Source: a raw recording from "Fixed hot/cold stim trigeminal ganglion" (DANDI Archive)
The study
The authors image larval zebrafish by two-photon microscopy while flowing water is warmed and cooled in a fixed sequence, to study neurons of the trigeminal ganglion (somatosensory neurons of the head); the description also names the lateral hypothalamus.

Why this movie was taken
It is one of many recordings, several planes per fish, not chosen for what it shows; it may be uneventful. Fish 50, 5 days post fertilisation, nac -/-; Elavl3-H2B:GCaMP6s, plane index 0. The nuclear calcium indicator brightens as activity raises calcium. The plane was aimed at the trigeminal ganglion, but neighbouring brain and ganglia may be in the field and nothing is labelled. The file name says 'vglut', possibly a second label. Single grey panel, 0-1073 s, 198 frames, each averaging 13 raw frames (5.4 s), so brief events are blurred. Pixels 0.434 µm (field about 167 µm); fixed contrast; no motion or bleaching correction. Shifts sideways or in depth can mimic activity. Water: about 24.7 °C at 0 s, 19 at 78 s, 25.6 at 115 s, 30.9 at 174 s, 33.9 at 226 s, about 32 until 320 s, 19 at 415 s, 18.3 at 499 s, about 25 from 544-627 s, 32 from 663-737 s, 24.5 at 868 s, about 18.5 from 925-971 s, 28.9 at 1023 s, 25.9 at 1053 s, 31.4 at 1073 s.

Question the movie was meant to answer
Does fluorescence of neuronal nuclei in this plane change with water temperature, and if so, in which cells and when?

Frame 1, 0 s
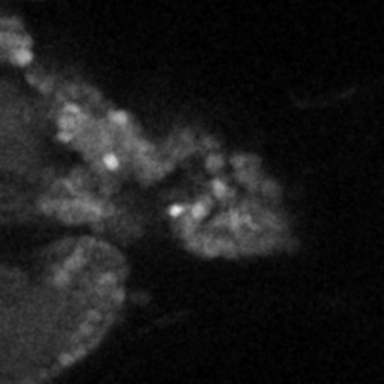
The trigeminal ganglion carries touch, chemical and temperature signals from the skin of the larval head into the hindbrain. Its neurons send one branch to free endings in the skin and another to the brain. In earlier zebrafish work, heat-gated channels such as TRPV1 excite some of these cells, and calcium imaging found some trigeminal neurons that respond to heating and others that are suppressed by it. Here H2B:GCaMP6s reports the calcium that follows spiking, but slowly, because it sits in the nucleus. The water will pass through cold and warm periods, so a temperature-tuned neuron should brighten or dim repeatedly with them.

The packed nuclei form an oblique strip and a separate compact cluster beyond it, away from the larger rounded tissue. These are probably ganglion cells, with the rounded tissue, its nuclei lining a diffuse interior, probably brain; no label confirms either, and neighbouring cranial ganglia are possible.

At about 24.7 °C most nuclei are dim to moderate. A few, roughly 5-7 µm across, stand out, including one on the strip's inner side and one at the near edge of the outer cluster. They may be active, but strong indicator expression, a second label or an unhealthy calcium-loaded cell could look the same. This is a starting level, not yet a response.

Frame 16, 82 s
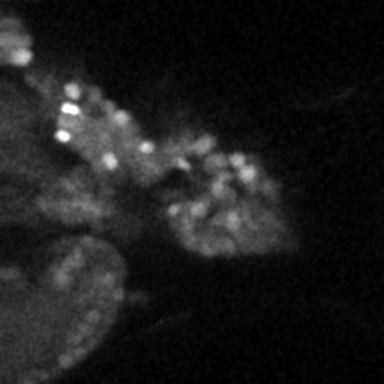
A subset of presumed ganglion neurons is probably being driven by cooling, as the water falls from about 24 °C at 30 s to 19 °C at 78 s. Two nuclei at the strip's brain-side end brighten from about 32-38 s and become the brightest in the field. Nuclei on the bridge and along the outer cluster's upper edge rise between about 40 and 75 s, and another joins at the strip's brain-side end by 82 s. A nucleus near the strip's outer end brightens earlier, by 21-27 s, when the water has barely cooled, so temperature is not its obvious cause.

The staggered order could reflect different cold thresholds, or different delays before nuclear calcium builds up. Most stay bright, though one bridge nucleus eases by 82 s as cooling stops. Teleosts lack TRPM8, the main mammalian cold channel [PMC8857925]; other cold-sensitive channels, or leak potassium channels that close in the cold [PMC11273221], are possible.

The bright nucleus on the strip's inner side barely changes, so its level looks constitutive. The one at the outer cluster's near edge dims steadily from the first frames, before the water cools, so lost warm drive is unlikely. A brief whole-cluster change at 27-32 s, with nuclei appearing along its outer corner, looks like movement but would not explain sustained rises in single nuclei beside steady neighbours. Rewarming will test the link.

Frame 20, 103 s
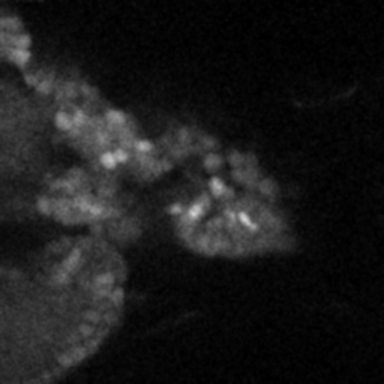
Several presumed ganglion neurons lose the brightness they gained in the cold as the water rewarms from about 19 toward 25 °C. Nuclei on the bridge and the outer cluster's upper edge dim from about 82-87 s, and the two brain-side nuclei, still near their peak at 87 s, drop to little more than half by 93 s. The rest of the section looks much the same over those frames, so cold-driven neurons losing their drive fits better than a changing plane. Their disappearance by 98-103 s is less clear, because different nuclei then appear in the presumed brain and along the strip, and the plane has probably shifted in depth.

Three nuclei between the strip and rounded tissue shine only at 93 s, before that shift. They may fire briefly at the onset of warming, although vanishing in one step is fast for a nuclear indicator.

Different outer-cluster nuclei brighten by 98-103 s, as does a neighbour of the still-bright inner nucleus. They may be warming-excited neurons, or cells newly entering focus. Repeated cooling must separate tuning from drift.

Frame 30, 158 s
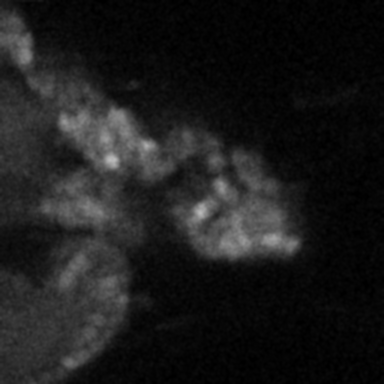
The presumed ganglion shows no convincing heat response yet as the water warms from about 25.5 to 29 °C. Nuclei at the outer cluster's outer corner look ordinary until 142 s, brighten slightly by 147 s and clearly by 158 s, when several adjacent ones rise together. The same corner lit up at 27-32 s, near 24 °C, when the cluster also moved. The tissue now shifts by 1-2 µm and nuclear outlines blur, so cells from another depth have probably entered the plane. A heat-gated channel such as TRPV1 is not needed to explain them.

Other cells change while the water hovers near 25 °C. A nucleus at the cluster's strip-facing edge peaks at 114-120 s, then fades as the water slips back from 25.6 to 24.5 °C at 137 s. It may prefer warmth, but the strip's inner nucleus dips by about a third at 114 s, so the plane differs there too. A nucleus on the strip's outer side shines mainly at 131 s. The elongated nucleus bright at 103 s is already gone by 114 s, so my suggestion that it was warming-excited now looks weak.

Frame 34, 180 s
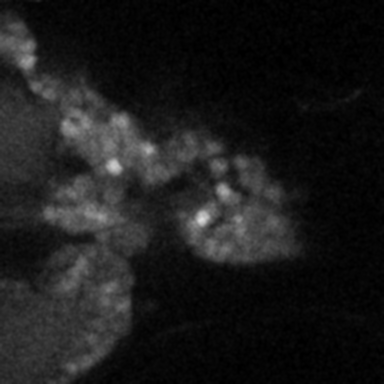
The outer-corner nuclei of the outer cluster still look like cells passing through the plane rather than heat-driven neurons. Two or three adjacent ones reach full brightness at 163-169 s, then become indistinct by 174 s, although the water holds at 30.6-30.9 °C. Neurons can adapt to steady heating, but nuclear calcium usually decays over several seconds or more, not in one 5.4 s step across neighbouring cells. Streaks from movement appear at 163 s, and by 174 s a ring of nuclei sharpens in the strip, so the corner cells probably left the plane. They may still be heat-driven, now out of view.

Better candidates for warm drive are two nuclei on the outer cluster's strip-facing side, which stay visible through both shifts to 180 s. The lower one grows brighter by 163 s and holds. However, it was brighter still at 114-125 s in 25 °C water, so its level does not grade with heat, and the strip's inner nucleus also changes with each shift, so focus contributes. Sustained brightness near 34 °C, then loss on cooling, would support tuning.

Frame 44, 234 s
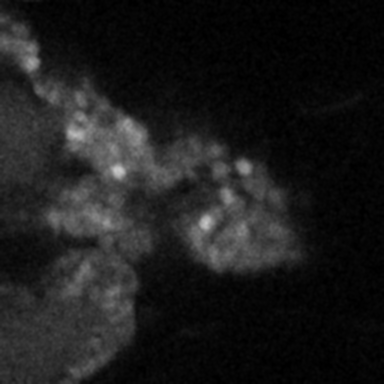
Near the warmest point, 33.9 °C at 226 s, the ganglion shows no broad heat response. Noxious-heat responses of zebrafish trigeminal neurons have been recorded above 37 °C [PMC12633415], so this water may lie below threshold for such cells.

On the way up the water dips from 30.9 to 29.1 °C at 174-196 s. An upper brain-facing strip nucleus that rose in the first cooling brightens again at 196-201 s and fades by 206-212 s as heating resumes. Even this small cooling may drive it, although the section also changes.

A nucleus at the outer cluster's upper edge, near the bridge, brightens at 228-234 s while its rounded neighbour barely changes. A high-threshold heat neuron could do this, but the same position also rose in the first cooling, and the tissue is moving again.

The lower of my earlier warm-drive candidates dims at 196-212 s and returns by 217 s. That follows the dip with a lag, but also follows the changing plane, and at 34 °C it is no brighter than at 25 °C. The nucleus near the strip's outer end fades between 196 and 217 s as the water heats from 29 to 33 °C. Heat suppression could do this, yet it stayed bright at 31 °C.

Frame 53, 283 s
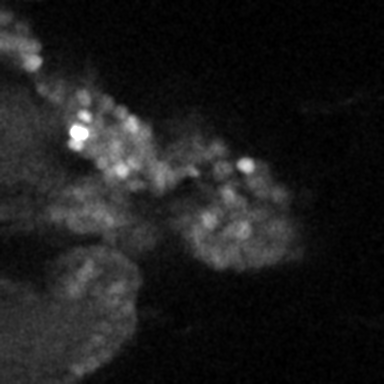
A small group of presumed ganglion neurons at the strip's brain-facing edge becomes brighter as the water eases from its 33.9 °C peak to about 32 °C. Two or three adjacent nuclei climb between 234 and 261 s and all three are distinct at 267-272 s. The upper and lower ones also responded to the first cooling, so the small fall in temperature may help drive them, but the plane is changing until about 256 s and focus probably contributes to the rise. They then stay bright in nearly constant 32 °C water, which cooling does not explain.

The middle nucleus behaves differently: it flares at 250 s, dims by 261 s, and by 277-283 s is the brightest in the field, while its neighbours change little. A late burst of firing could do this, whether from prolonged heating, touch or flow, or spontaneous activity.

The nucleus at the outer cluster's upper edge remains bright to 283 s. Because it also rose in the first cooling, sustained warm drive is not a simple explanation, and a lasting change in plane could look similar. The lower of my earlier warm candidates fades by 261 s despite steady warmth, through adaptation or focus, weakening its case. Cooling should separate these options.

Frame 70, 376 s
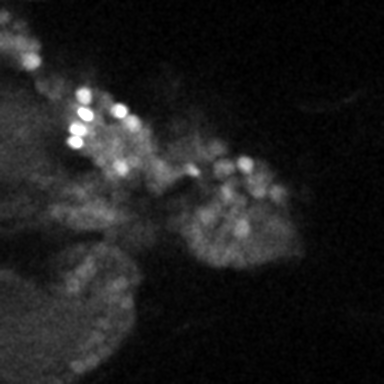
Falling temperature is probably recruiting presumed ganglion neurons in the strip as the water leaves 32 °C after 320 s and passes through about 29 °C at 343 s to 24 °C at 376 s. The clearest is a nucleus on the strip's outer side, which has brightened only slowly until now and rises steeply from 343 to 364 s beside a steadier neighbour. On the brain-facing edge, the lower nucleus strengthens from 326 s and the uppermost rises from 364 to 376 s. These cells were already in place and the section is steady, so real calcium entry fits better than a new focal plane. The stagger could reflect different cooling thresholds.

The lower nucleus on the outer cluster's strip-facing side, my earlier warm candidate, flares at 326-332 s and stays bright for about 25 s before fading by 364 s. It does this while the water cools from 31 to 27 °C, which is hard to reconcile with heat drive.

The middle brain-facing nucleus fades by 316 s, flares at 332-354 s, fades, and flares again at 376 s. Such bursts in both warmth and cooling make my prolonged-heating idea unlikely; spontaneous firing or touch are possible. Brief flares near the bridge at 359 s are similarly ambiguous.

The nucleus on the outer cluster's upper edge stays bright despite cooling, further weakening warm drive.

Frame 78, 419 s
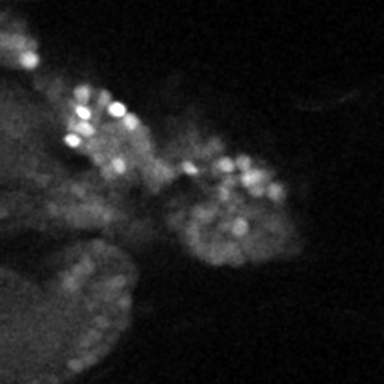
Continued cooling, from roughly 24 toward 19 °C, separates the presumed ganglion neurons into sustained and transient responders. The outer-side strip nucleus and two brain-facing ones stay near the top of the display range through 419 s, fitting maintained cold drive, although further rises or modest falls would be hidden there. The uppermost brain-facing nucleus peaks near 392-398 s, then fades while the water still cools. It may signal the change itself, adapt, or prefer an intermediate temperature. The middle one flares again at 376-392 s and fades, still following no simple temperature rule.

A second group, along the outer cluster's upper outer edge, comes on later. Two nuclei rise from about 381 s and peak at 387-397 s, another beside them climbs until 419 s, and the rounded nucleus nearest the bridge brightens gradually, perhaps through lower cold thresholds. The upper-edge nucleus that was bright in the warmth dims after 398 s. The layout changes only gradually, making a large depth shift unlikely.

In the presumed brain, a nucleus at the edge of the field lights up abruptly at 398 s with two fainter ones nearby, and fades by 419 s. That suggests a brief burst; what triggered it cannot be seen.

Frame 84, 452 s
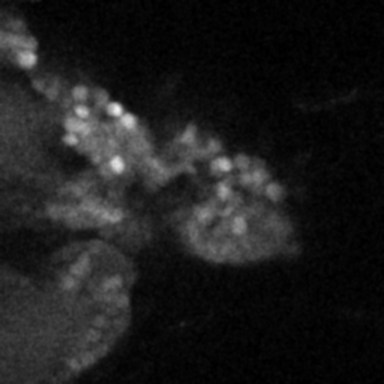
Several presumed ganglion neurons recruited by cooling are losing activity although the water stays near 19 °C, so they probably signal the fall in temperature or adapt to steady cold. The two brain-facing strip nuclei, at full brightness until about 430-435 s, fall to roughly 55-65% of it by 452 s. The uppermost one has been fading since about 400 s, and the nuclei along the outer cluster's upper outer edge decline from about 425 s. Falls over 20 s or more fit nuclear calcium clearing as firing slows. Reduced current through cold-sensitive channels could cause this, but the movie cannot identify them.

The outer-side strip nucleus behaves differently. It is still at the top of the display range at 435 s, dips by about a fifth at 446 s and is already recovering by 452 s, beside a neighbour that changes little. Maintained cold drive therefore remains possible for this cell.

The rounded nucleus at the outer cluster's strip-facing end also stays bright. The elongated bridge nucleus dims by 430-436 s. Other nuclei sharpen on the bridge and in the deeper tissue from about 447 s, suggesting a small change in depth that may exaggerate the later losses, although fading began before it.

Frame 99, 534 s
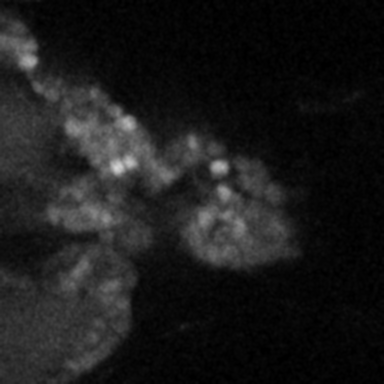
Rewarming from about 18 °C toward 25 °C is probably switching which presumed ganglion neurons are active. The outer-side strip nucleus is back at full brightness by 468 s in steady cold, weakens from about 484 s, and falls steadily to a third by 523-534 s while its adjacent neighbour stays visible. Its recovery argues against simple adaptation. Irregular or maintained firing in the cold that stops with warming fits better, although the fall begins slightly before rewarming at 499 s.

As it fades, a nucleus beside the constitutively bright inner one appears faintly at 523 s and strongly by 534 s. A cell in that position also brightened during the first rewarming, so this repeat is the best evidence so far for warming-excited firing.

The rounded nucleus at the outer cluster's strip-facing end dims from 458 s in the cold, so it is not a sustained cold responder, then roughly doubles at 528-534 s. It did not brighten in the first rewarming, so a warming response is unconfirmed. Cluster nuclei blur and the deeper tissue changes around 534 s, so a returning focal plane could mimic part of this.

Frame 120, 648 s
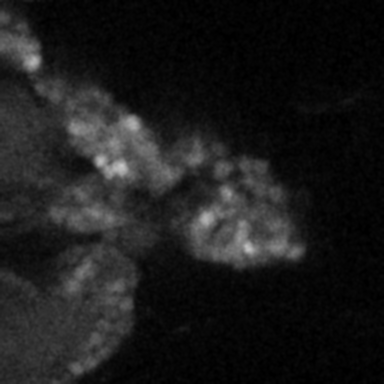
Some presumed ganglion neurons may signal warming itself rather than warmth. Both rewarming candidates lose their brightness by 556 s, though the water stays near 25 °C: the neighbour of the constitutively bright inner nucleus and the rounded nucleus nearest the strip. Brief firing would do this, but the plane also changes around 540 s. The neighbour stays dim through the plateau, then returns at 620-632 s. Its rise begins slightly before the water warms at 627 s, so this third rise is only weak support for a warming response. The rounded one does not return.

The middle brain-facing strip nucleus fires two strong bursts in steady 25 °C water, at about 566-577 s and 593-599 s, each fading within about 15 s. No temperature change accompanies them, fitting spontaneous firing or touch.

By 648 s, near 30 °C, nuclei along the outer cluster's outer corner brighten together, as they did at 27-32 s near 24 °C and at 158-169 s. The tissue moves again and the nuclei around the inner one change, so movement exposing the same cells explains them better than heat.

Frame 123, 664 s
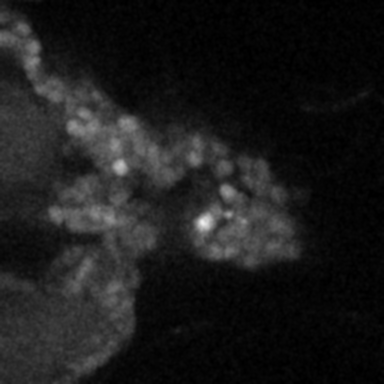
The outer-corner nuclei of the outer cluster are probably not showing a heat response; the larva's tissue is more likely moving through the focal plane as the water warms from about 30 to 32 °C. These presumed ganglion neurons are bright at 648 s, indistinct at 654 s, bright again at 659 s and indistinct at 664 s. Nuclear calcium is unlikely to clear and refill across neighbouring cells in 5.4 s steps. The inner nucleus's neighbour also dims by 648 s while heating continues, weakening its case as a warming detector. Struggling in the heat could cause such movement, but this is a guess.

The lower nucleus on the cluster's strip-facing side, the early warm candidate, stays visible throughout. It is brighter at 664 s than at 654 s, when the section looks similar, becoming the brightest in the field. Calcium entry during heating fits, although sharper focus may contribute. The same nucleus also flared at 326-354 s while the water cooled, so heat cannot be its only drive; the plateau near 32 °C will test whether this rise persists.

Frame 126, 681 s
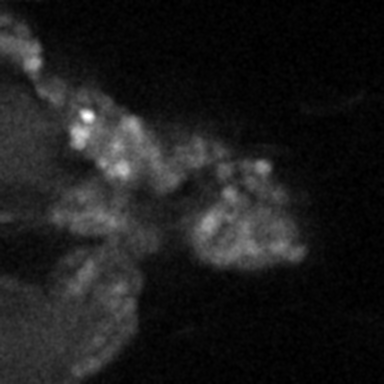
Two presumed ganglion neurons probably become more active early in the 32 °C plateau, while the section keeps alternating: 664 s resembles 675 s, and 670 s resembles 681 s, so I compare like with like. The upper nucleus on the strip's brain-facing edge jumps at 670 s and is still clearly brighter at 675 s than at 664 s, which suggests real calcium entry. Its lower neighbour brightens mainly at 670 and 681 s, so focus may explain that. This group was also active in the earlier sustained warmth, but it flared in cooling and near 25 °C too, so heat, touch or spontaneous firing all remain possible. A nucleus at the outer cluster's upper outer corner is distinct at both 675 and 681 s, a second candidate for a delayed response.

The lower heat candidate on the cluster's strip-facing side is dimmer at 675 s than in the matching section at 664 s, and fades further by 681 s. Sustained heat drive now looks unlikely; a brief response with adaptation is possible, as is residual drift.

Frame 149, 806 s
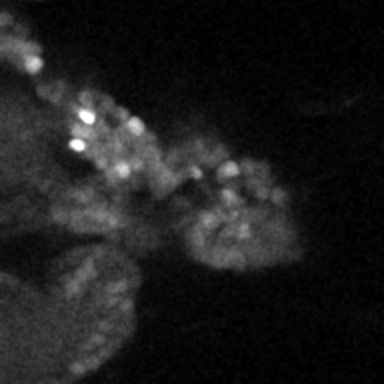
Cooling from the 32 °C plateau to about 26 °C is probably recruiting presumed ganglion neurons again. The upper and lower nuclei on the strip's brain-facing edge jump at 762 s, when the water has fallen only about 1.5 °C, to 30.5 °C. They dip at 773 s and are strongly bright again from 784 to 806 s. Neurons here brightened in the first cooling too, so the falling temperature is a likelier drive than absolute cold. The layout is steady, with only a slight section change between 741 and 763 s. The rounded nucleus near the bridge rises from 778 s and further by 806 s, joining later as in the previous cooling; a small bridge nucleus strengthens from about 746 s.

The plateau itself brings only brief flares. The outer cluster's upper-corner nucleus peaks at 703 s and is lost by 718 s. Another inside it, which rose in both earlier coolings, shines from 735 to 757 s and fades by 773 s; it switches on before the water cools. The upper brain-facing nucleus was indistinct from 703 to 741 s, so its earlier rise was not maintained by heat.

The nucleus bright on the strip's outer side is the steady neighbour; the outer-side cell recruited in the previous cooling stays dim here, so this cooling has not reached its threshold.

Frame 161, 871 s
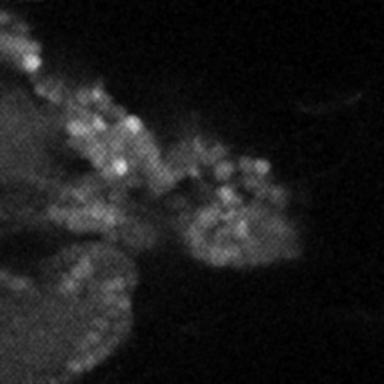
Presumed ganglion neurons recruited by cooling fall silent one after another as the cooling itself slows. The water drops about 5 °C from 762 to 810 s, then only from 25.7 to 24.5 °C by 868 s. The upper and lower brain-facing strip nuclei dim from 817 s and reach baseline over the next 40 s, although the water is colder than when they switched on. Drive by the rate of fall, or adaptation, would explain this better than absolute cold.

Just as they fade, a nucleus inside the upper one lights up at 811 s and another on the bridge's outer edge at 817-822 s. The bridge nucleus dims by half within about 20 s and is near baseline after 50 s, a pace that fits slow nuclear calcium clearance; the inner one fades only partly and keeps a moderate level. The rounded nucleus near the bridge dims by 828 s. A slight depth shift around 817 s may sharpen the exchange.

The middle brain-facing nucleus flares at 839-850 s and is lost by 861 s, again like an irregular burst. A nucleus at the outer cluster's upper corner rises by 833 s and stays moderately bright, further weakening heat drive there.

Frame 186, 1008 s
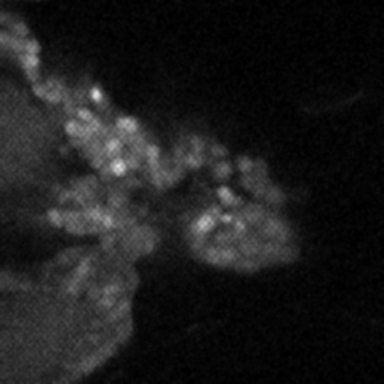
The final cooling, from 24.5 °C at 868 s to 18.8 °C at 925 s, again recruits presumed ganglion neurons in sequence. The upper and lower brain-facing strip nuclei flare at 882-887 s, as soon as the water starts to fall, and drop by 904 s. The bridge's outer-edge nucleus flares at 887-893 s and again near 920 s, and the rounded nucleus beside it rises by 915 s, then eases in steady cold.

Other cells fire on in the cold. The outer-side strip nucleus appears at 898 s and climbs slowly until 974 s, long after the water has settled near 18.5 °C, and the upper brain-facing one climbs back to full brightness by 942-953 s. Steady cold can therefore maintain firing in some neurons.

As rewarming begins, the outer-side nucleus and a bridge nucleus fall by half at 980-991 s. Over the same frames the neighbour of the constitutively bright inner nucleus brightens, with nuclei at the strip's bridge end and the outer cluster's upper edge; one between the strip and rounded tissue shines at 991 s, as at 93 s. The section still matches, so this exchange is probably real and restores the inner neighbour's case.

From 996-1002 s the brain outline and many nuclei change together, indicating a depth shift. The outer-cluster nucleus bright by 1008 s may simply have entered the plane.

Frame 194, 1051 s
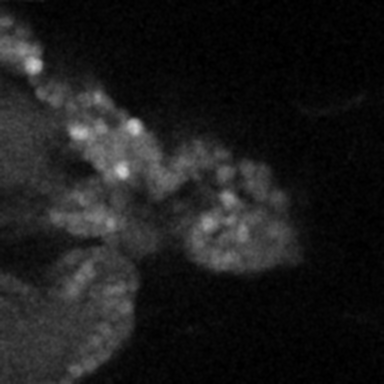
The brief cooling from 28.9 °C at 1023 s to 25.9 °C at 1053 s brings no clear recruitment of the presumed ganglion neurons that answered earlier coolings. The outer-side strip nucleus that climbed in the previous cold stays at its dim resting level, and the upper brain-facing nucleus does not brighten. The fall of about 3 °C from a warm level may be too small or too slow for them, or the cells may lie partly out of the present plane.

The one marked flare is in the middle brain-facing nucleus: inconspicuous at 1024 s, bright by 1029 s, peaking at 1035 s and faded by 1040-1051 s. This cell has burst in warmth, in cooling and at constant temperature, so the burst need not be a cooling response.

The steady neighbour on the strip's outer side brightens gradually to 1051 s, but nuclei along the presumed brain's edge sharpen over the same period and this cell has dimmed and recovered with earlier shifts of plane. The tissue drifting back through focus explains it better than calcium. The elongated outer-cluster nucleus dims and looks rounder as well, so it is probably leaving the plane, though lost warm drive is possible. The strip's inner nucleus again barely changes.

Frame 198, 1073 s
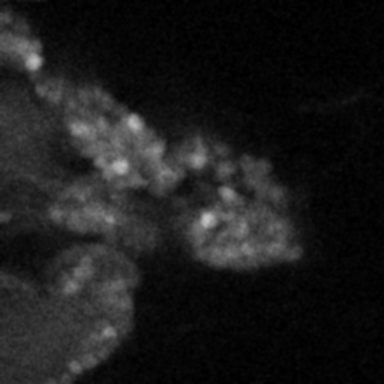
Renewed heating, from 25.9 °C at 1053 s to 31.4 °C, ends with one presumed ganglion neuron brightening: the lower nucleus on the outer cluster's strip-facing side. It is faint at 1057 s, rises a little by 1062-1068 s and becomes the brightest in the cluster at 1073 s, as it also did near 32 °C at 664 s. Heat-evoked calcium could do this, but most of the rise comes in the last step, when the section shifts again: a bridge nucleus appears at once, the cluster's outer corner sharpens, and the strip's inner nucleus dips. The same cell was also bright at 114-125 s near 25 °C and flared at 326-354 s in falling temperature, so heat tuning is not established.

A nucleus at the strip's bridge end strengthens slightly at 1062-1068 s, echoing the rewarming at 986 s, then blurs. The steady neighbour on the strip's outer side dims slightly with the shift.

Overall, responses to cooling remain better supported than heat responses, most of which coincide with tissue movement.

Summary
The trigeminal ganglion sends temperature signals from the head's skin to the brain. Here the slow nuclear indicator suggests that a minority of presumed ganglion neurons change activity with water temperature, while most change little.

During the first cooling, strip, bridge and outer-cluster nuclei rose at 32-82 s and began to fall at 82-93 s on rewarming, before a depth shift at 98-103 s. In the second cooling, strip neurons rose at 343-376 s and outer-cluster neurons from 381 s; many faded from about 430 s in steady cold, but an outer-side strip nucleus held until rewarming approached. Cooling after the 32 °C plateau switched on two brain-facing strip nuclei at 762 s, and they faded after 811 s as cooling slowed. They flared again at 882-887 s in the final cooling, while the outer-side nucleus climbed through steady cold to 974 s and fell by 991 s on rewarming. Cold-sensitive currents, some adapting, could explain this, but the movie identifies no channel.

A few cells brightened on rewarming. Heating to 34 °C brought no broad response. One strip nucleus stayed fairly bright throughout, probably reflecting its resting calcium or strong indicator expression.

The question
The movie answers this partly. Some nuclei probably change with water temperature, most convincingly strip neurons: the outer-side nucleus at 343-364 and 898-974 s, and the brain-facing pair at 32-93, 762-811 and 882-887 s. The pair follows falling temperature more than absolute cold, although it was also bright in steady warmth after 250 s and the upper one in steady cold at 942-964 s. The outer-side nucleus is better described as active in the cold. Rewarming responses at 534 and 980-991 s are weaker, but the later one came before the plane shifted, as cold-active cells fell. No heat response is established: the best candidate, on the outer cluster's strip-facing side, was bright at 114-125 s near 25 °C and flared at 326-354 s during cooling. Similar sections return after several warming steps, so movement is partly locked to temperature and mimics tuning, notably near 98-103, 158-174, 535, 648-681 and 996-1002 s. The brightest nuclei reach the display limit, which hides their true amplitude. In another larva given nearly the same sequence, some nuclei also rose in three or more coolings, but few cells here and none in this fish's next plane did so.

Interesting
1. Cooling neurons may be of two kinds: brain-facing strip cells that switch on early in a fall and stop when it slows, and an outer-side strip cell that builds up in the cold and stops on rewarming. Different channels, thresholds or adaptation rates could do this. I am moderately confident in the difference, which rests on few cells in one fish. Volumetric imaging during cooling ramps of different speeds, followed by long cold holds, would test it.

2. A neighbour of the constitutively bright inner nucleus appeared during warming at 103, 534 and 980-991 s. It could detect warming or fire when cold suppression ends. Confidence is low to moderate: it also rose at 620-632 s, starting before the water warmed, and was raised at times near 32 °C and during cooling, while depth shifts accompany some events. Randomised warming steps from cold and neutral baselines, with a calcium-independent nuclear label, would separate these options.

3. The middle brain-facing strip nucleus burst at about 277-299, 332-354, 375-392, 566-577, 593-599 and 838-849 s, in warmth, cooling and constant 25 °C water. It may fire spontaneously or respond to touch or flow. Confidence that it follows no simple temperature rule is moderate to high; the cause is a guess. Constant-temperature recordings with controlled touch, flow and tail tracking would test it.

